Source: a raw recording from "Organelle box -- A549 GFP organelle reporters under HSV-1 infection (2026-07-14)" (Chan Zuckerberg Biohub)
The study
Live A549 human lung adenocarcinoma cells, each well carrying one GFP-tagged organelle marker, are left uninfected or infected with mCherry-tagged herpes simplex virus 1 (HSV-1) at MOI 3 and imaged by spinning-disk confocal every 3 h.

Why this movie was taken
It is one of 32 infected fields (wells C6, D6) with this marker, alongside 17 uninfected fields (A6, B6), collected to record an organelle marker, cell shape, nuclei and virus together. It was not chosen for what it shows. Four panels of one field: top left, GFP-ATP1B3, a plasma membrane marker (maximum projection that may miss part of the cells' depth); top right, label-free phase reconstructed from brightfield; bottom left, the virus's mCherry, which fills infected cells; bottom right, Hoechst (DNA). The last three are single planes. Six frames, at 0, 3, 6, 9, 12 and 15 h after virus was added; 0.351 µm per pixel. Contrast is fixed, with gamma 0.7 on fluorescence; bright parts can saturate. There is no correction for bleaching, drift or focus. Cells can move, divide or detach unseen between frames.

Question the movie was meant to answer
Over 15 h with HSV-1, do the ATP1B3 signal, cell shape, nuclei and viral mCherry change, and if so when and in which cells?

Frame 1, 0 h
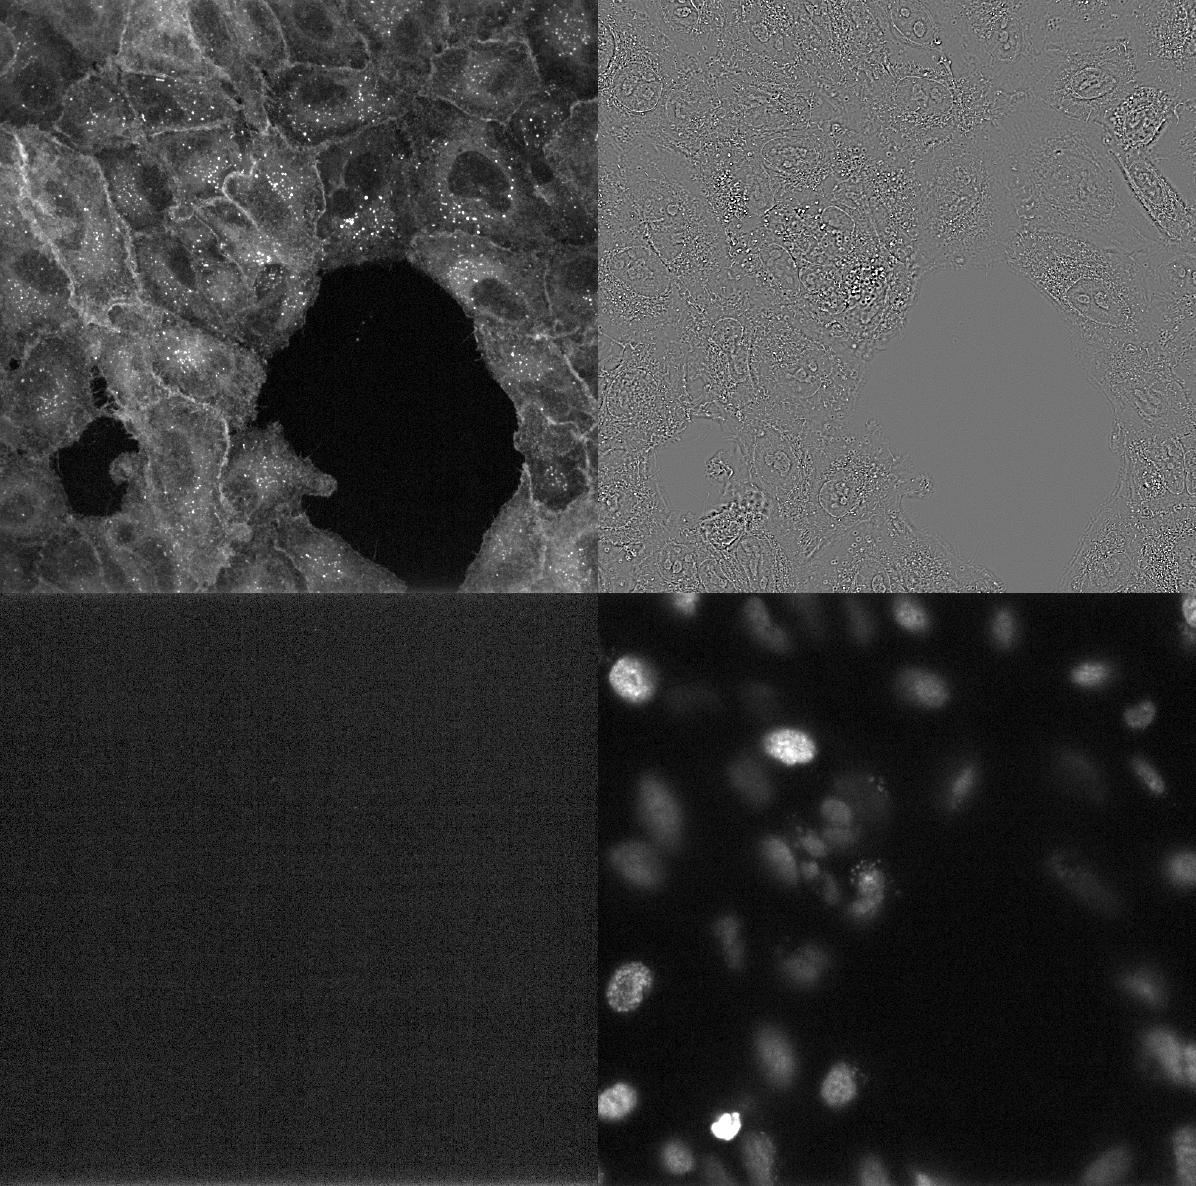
These A549 lung epithelial cells form a nearly continuous sheet. ATP1B3 is the β3 subunit of the Na⁺/K⁺-ATPase, which exports sodium and imports potassium; β subunits help the pump fold, leave the ER and reach the plasma membrane. The tagged subunit fits that route here, outlining cell contacts, veiling the cell surfaces and leaving nuclei darker, while bright puncta inside the cells are probably endosomes, lysosomes or other trafficking vesicles. Cells bordering the large gap extend fine membrane protrusions or retraction fibres onto bare substrate.

HSV-1 fuses with host membranes, sends its capsid to a nuclear pore, and transcribes and replicates its DNA in the nucleus. The experiment asks how that takeover alters the surface membrane, cell shape and chromatin. At MOI 3, if infection is random, about 95% of cells should receive at least one infectious virus.

No cell yet shows mCherry above background, as expected before viral gene expression, though this cannot exclude bound or entering virions. Most nuclei are smooth ovals, their brightness and sharpness depending partly on the focal plane. Some cells are already unusual: beside the small gap a rounded cell holds compact, intensely Hoechst-stained DNA and could be dividing or dying, which one frame cannot settle, and granular cells near the large gap contain clustered, fragmented-looking DNA. These are baseline features, too early to attribute to viral replication.

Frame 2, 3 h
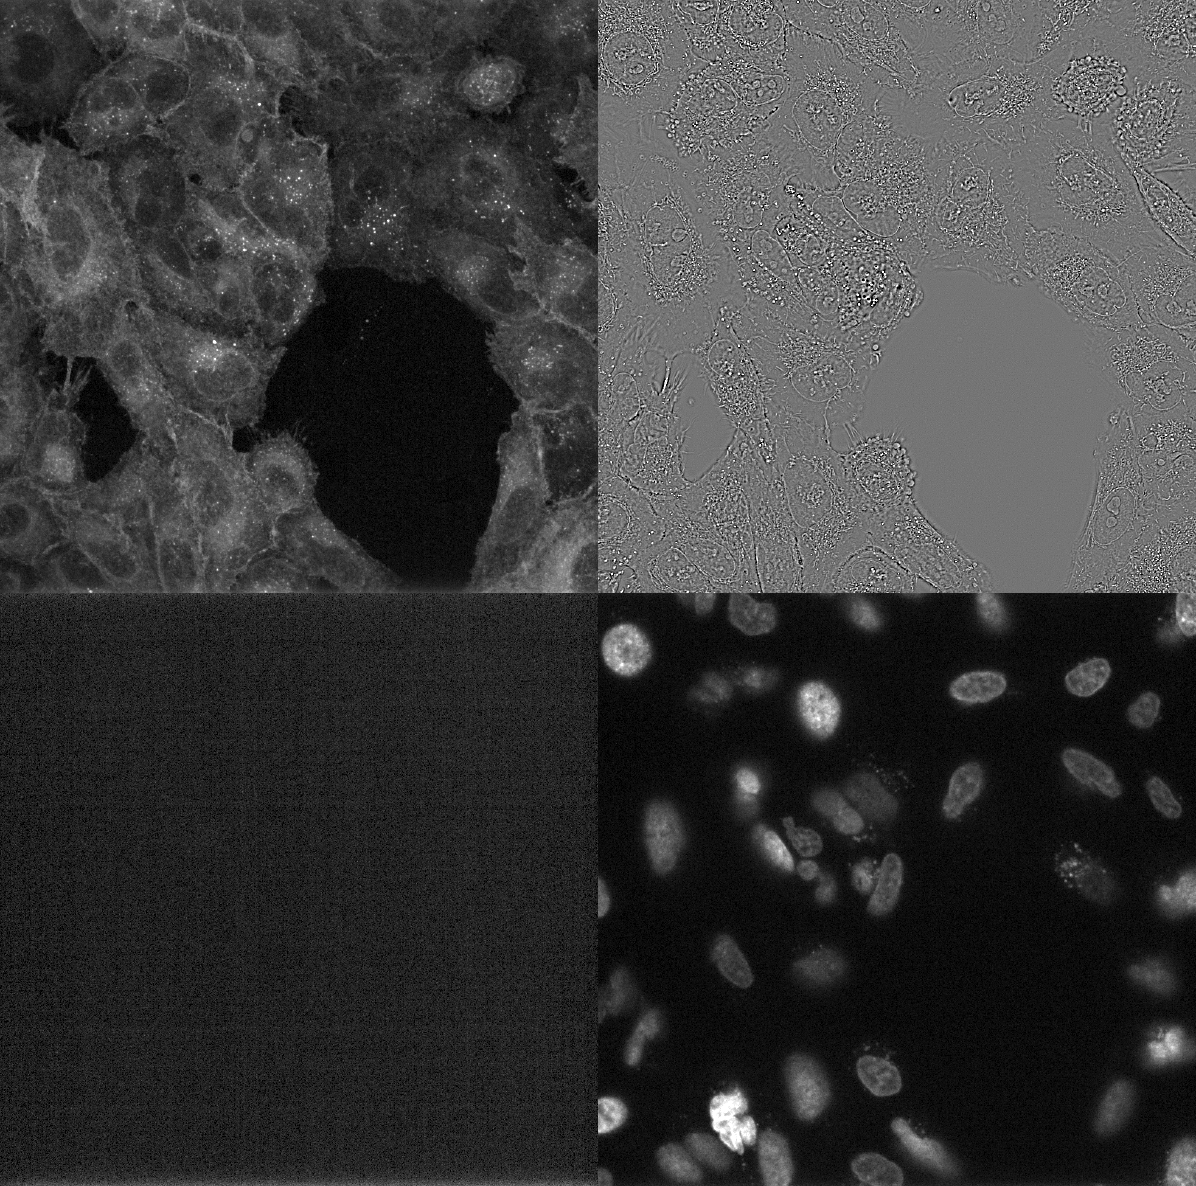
The sheet is loosening before viral gene product is clearly visible. Several cells have drawn in their edges, leaving fringed borders, narrow new gaps and retraction fibres across the small gap, while one cell near the upper right and another beside the large gap look more compact. Uninfected fields instead spread into their gaps over these 3 h, so infection, or something else in the inoculum, explains the retraction better than imaging stress. ATP1B3 outlines fewer sharp contacts, its puncta are less prominent and its surface haze is about a quarter dimmer. One uninfected field dimmed by nearly a fifth while two barely changed or brightened, so bleaching could account for part.

The virus's mCherry is at background except for a trace, just above noise, over the lobed cluster near the large gap. In Vero cells the immediate-early protein ICP4 forms nuclear foci by 2 h [PMC6832731], so early viral proteins could be acting before enough reporter matures.

Nuclei show crisper rims and texture, largely explained by better focus rather than viral chromatin margination. The clustered DNA near the large gap resolves into smooth lobes and small nuclei, favouring a long-standing nuclear abnormality, although one granular cell there has clumped DNA. Beside the small gap, the compact DNA has opened into a bright lobed mass of about 200 µm², up from 75. That expansion argues against progressive apoptotic condensation and would suit a cell leaving an abnormal mitosis, though this is a guess.

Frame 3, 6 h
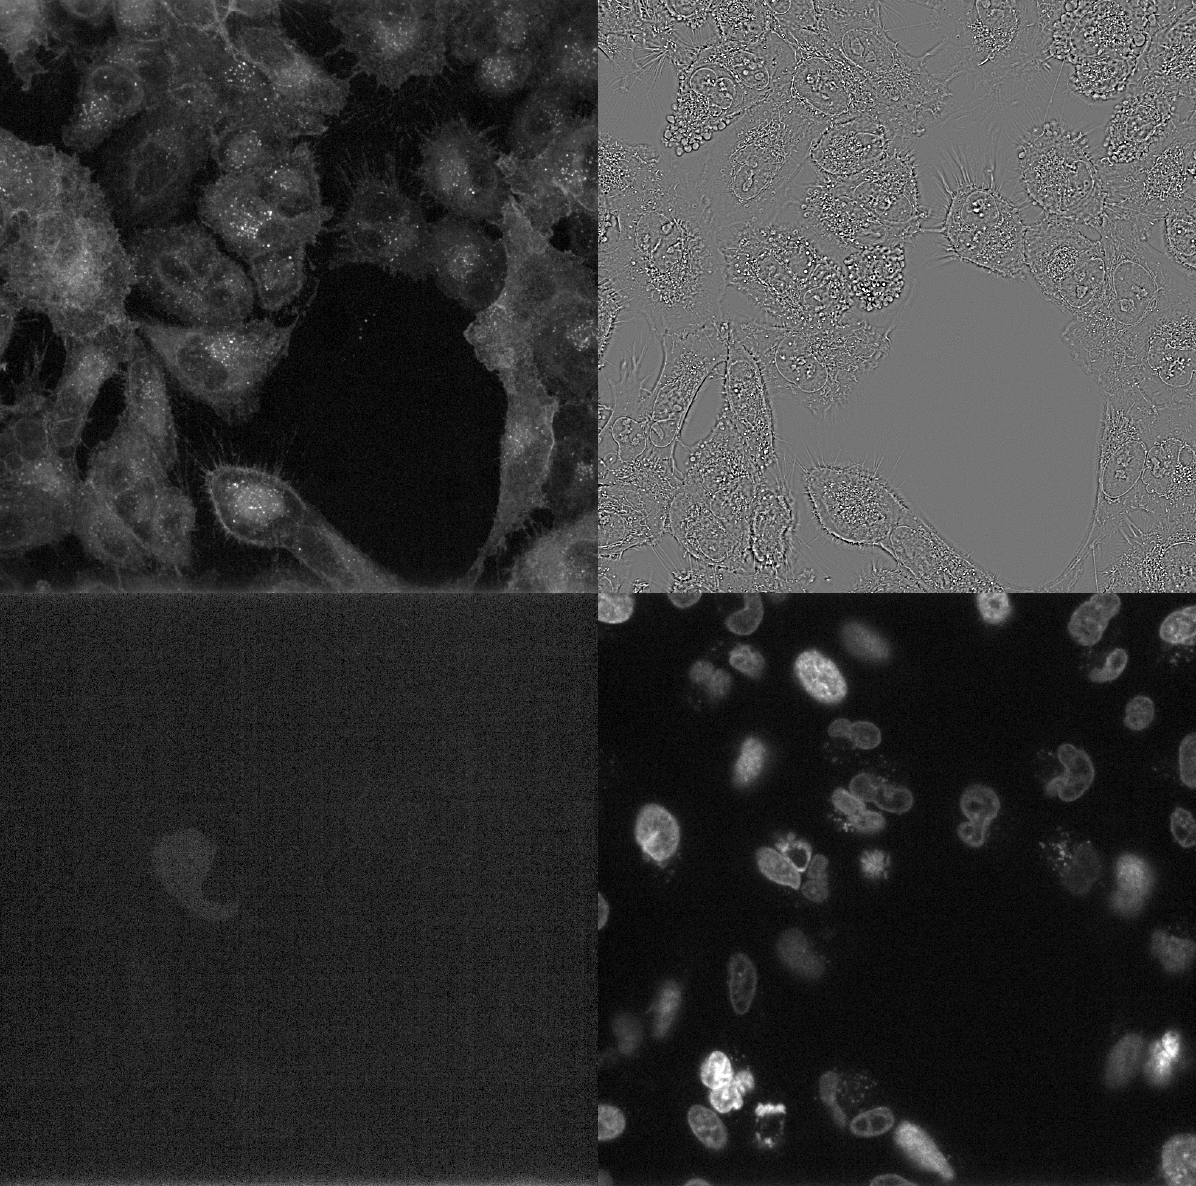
The cells are now contracting and separating from one another, and the first clear viral mCherry appears. ATP1B3 outlines compact, fringed cells with wider spaces between them; several trail retraction fibres, and some near the upper edge carry clustered blebs or vesicles. Uninfected fields at this age are flat and closing their gaps, so ordinary imaging stress is an unlikely cause. ATP1B3 remains on surfaces and in puncta, but its haze has fallen to about half its starting level, against 73–99% in uninfected fields, so the surface signal is declining along with the shared contacts.

One cell, overlapping the lobed nuclear cluster, shows faint mCherry, and at least three others, including the slender cell beside the small gap, carry a trace. Most contracting cells remain below detection: early viral proteins could alter adhesion and the cytoskeleton before reporter is visible.

Several nuclei that were smooth ovals are now indented, kidney-shaped or dumbbell-like, often beside extranuclear Hoechst puncta. Focus cannot explain this change in outline; contractile forces or a crowded perinuclear cytoplasm probably deform them. In the first positive cell, one nuclear lobe is already a bright Hoechst rim around a dark interior, perhaps chromatin displaced by an early replication compartment. Near the small gap, a nucleus with a dense chromatin cap and hollow interior suggests a dying cell, while the brightly stained nucleus beside it keeps smooth, textured lobes.

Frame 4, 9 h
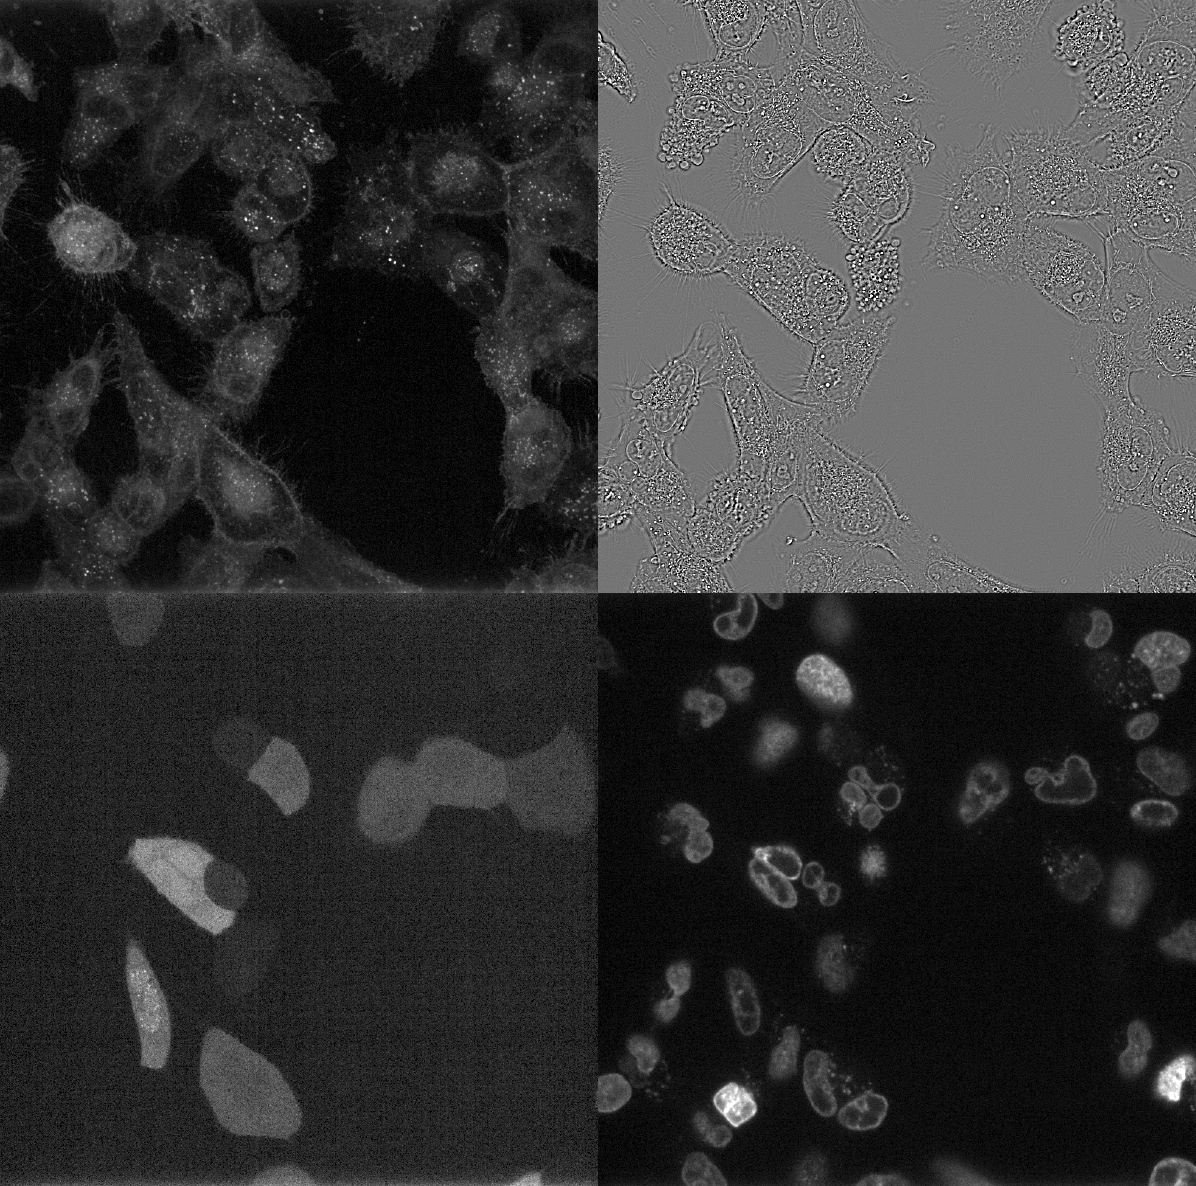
Viral gene expression has now taken hold in about fifteen cells, but unevenly. The cell that was faintly positive at 6 h is the brightest, while the slender cell beside the small gap went from a trace to bright with fine mCherry puncta, possibly accumulated reporter. Sharp steps in mCherry between touching cells argue against free cytoplasmic mixing. The lobed cluster, earlier linked to one positive cell, spans a bright cell and a dim neighbour. Differences in virus dose or time of entry could explain the spread; in single cells given more virus, HSV-1 expression starts earlier [PMC10901367].

Several positive cells have thin Hoechst rims around dark interiors, and one lobed nucleus now looks like several small rings. Uninfected nuclei show no such rims, and this probably reflects chromatin pushed outward by viral replication compartments.

Contraction does not track the reporter: a fringed, rounded cell near the left edge and several bleb-covered cells remain negative. Uninfected cells stay spread, so slow or arrested infection is likelier than general stress, though death is possible in some. ATP1B3's surface haze is now about 40% of its starting level while puncta persist in smaller numbers; uninfected fields keep 70–93%, so most of the loss goes with infection rather than bleaching. Reporter-negative cells have dimmed at least as much as positive ones.

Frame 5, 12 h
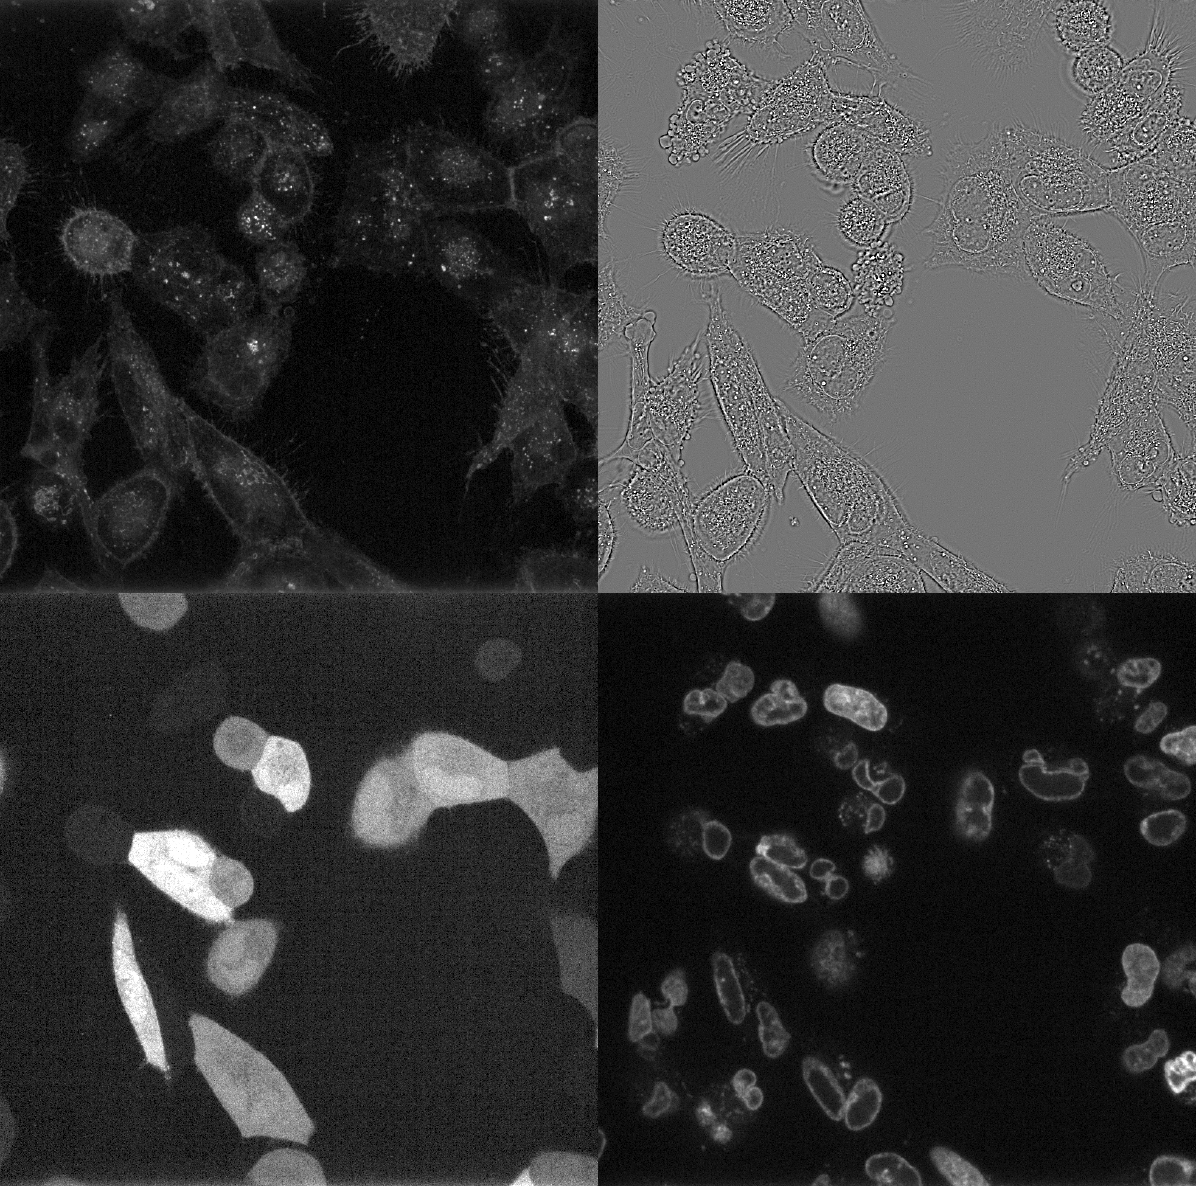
Viral expression is now strengthening within cells and appearing in new ones, so about half the nuclei in view lie in reporter-positive cells. Every clearly positive cell at 9 h has brightened. The dim neighbour of the brightest cell has risen steeply but still lags it, and a barely visible cell just below them is now strongly positive. The fringed, rounded cell I called negative is now faintly positive, so its contraction preceded detectable reporter; infection becomes a likelier cause there. A spindle cell lying against the bright slender one is also faintly positive. These late starters could be slow first infections or early spread.

In several cells mCherry is brighter over the nucleus than in the cytoplasm, probably because free reporter enters the nucleus while organelles exclude it from cytoplasmic volume. More nuclei now have thin Hoechst rims around hollow interiors, consistent with growing replication compartments.

Cells keep rounding or narrowing into spindles, yet a broad group beside the large gap stays spread and attached despite strong mCherry. ATP1B3 surface signal is down to under a third of its starting level, with bright clustered puncta in some cells. Uninfected fields still hold 65–84%, so bleaching cannot explain most of the loss; internalisation, blocked delivery or reduced synthesis could. One blebbed cell with clumped DNA remains reporter-negative, probably dying.

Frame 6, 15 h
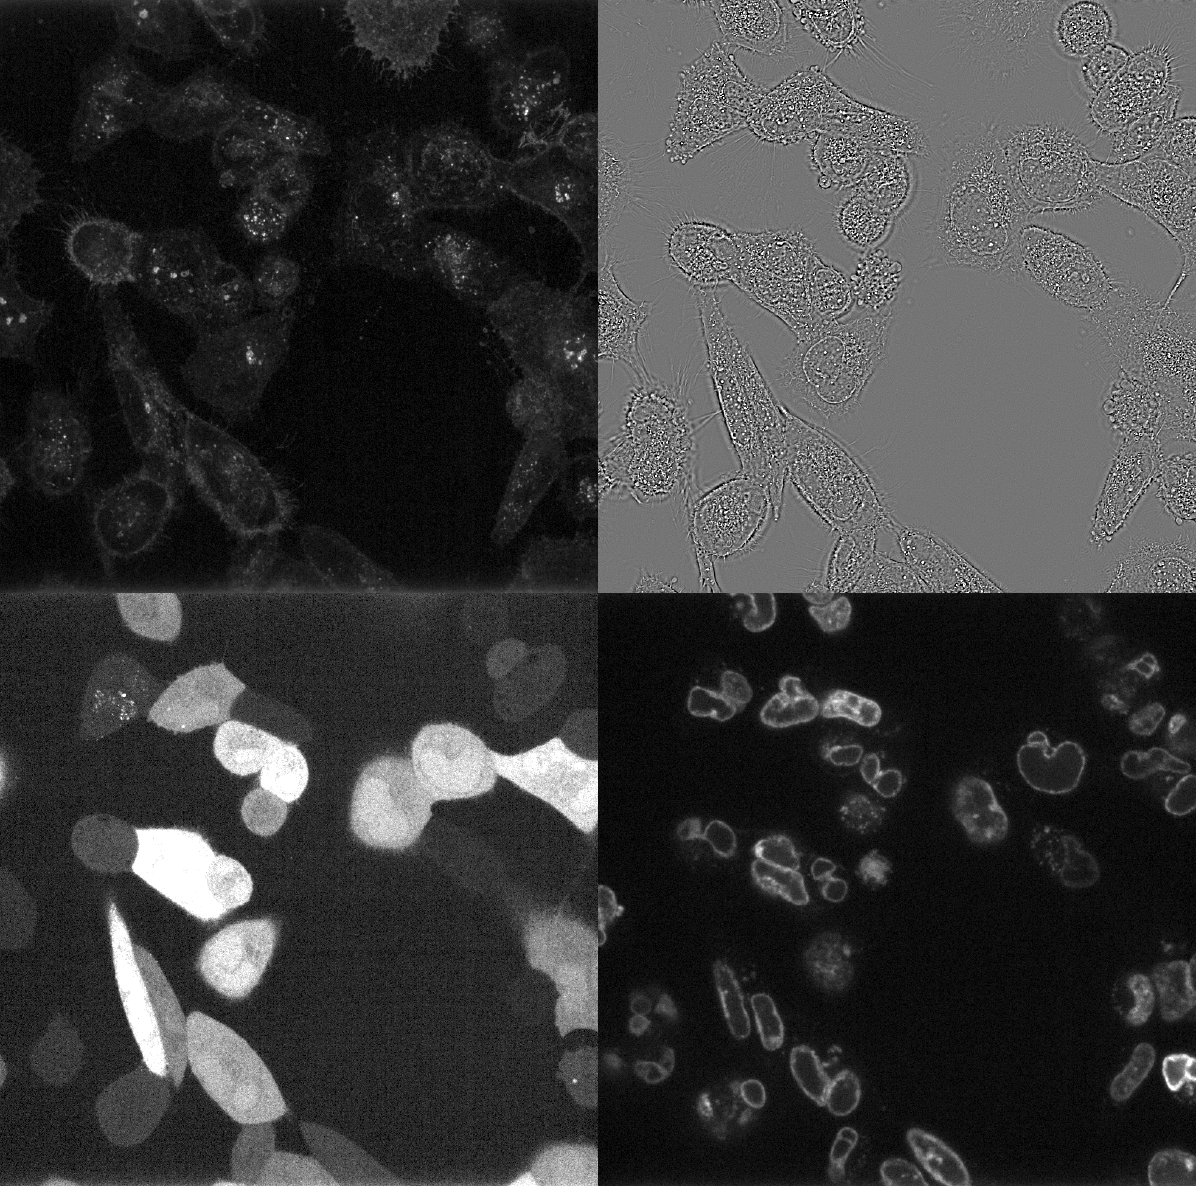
Infection is now deepening and recruiting late starters, so about nine in ten nuclei in view lie in cells with at least faint mCherry, up from about half at 12 h. The spindle cell touching the bright slender one went from faint to strong reporter in 3 h, and its folded nucleus is now a smooth, rimmed oval. Such neighbours suit local spread, but slow first infection remains possible.

Retraction has reached the formerly spread group beside the large gap: one cell has rounded, tethered to its neighbour by a narrowed bridge, and its hollow nucleus has grown by about a fifth in outline, consistent with expanding replication compartments.

Blebbing was not always terminal. The blebbed cell near the upper edge has lost most of its blebs, spread out, and gained weak diffuse mCherry plus bright puncta, perhaps endocytosed debris or reporter aggregates. The blebbed cell with clumped DNA remains negative.

ATP1B3 stands out more as clusters inside cells because the surface haze has fallen to about a quarter of its starting level; uninfected fields keep 64–83%, so infection accounts for most of the loss. Some strongly positive cells keep fringed outlines, and haze is no lower in the brightest reporter cells than in dimmer ones, so surface loss does not simply follow reporter level.

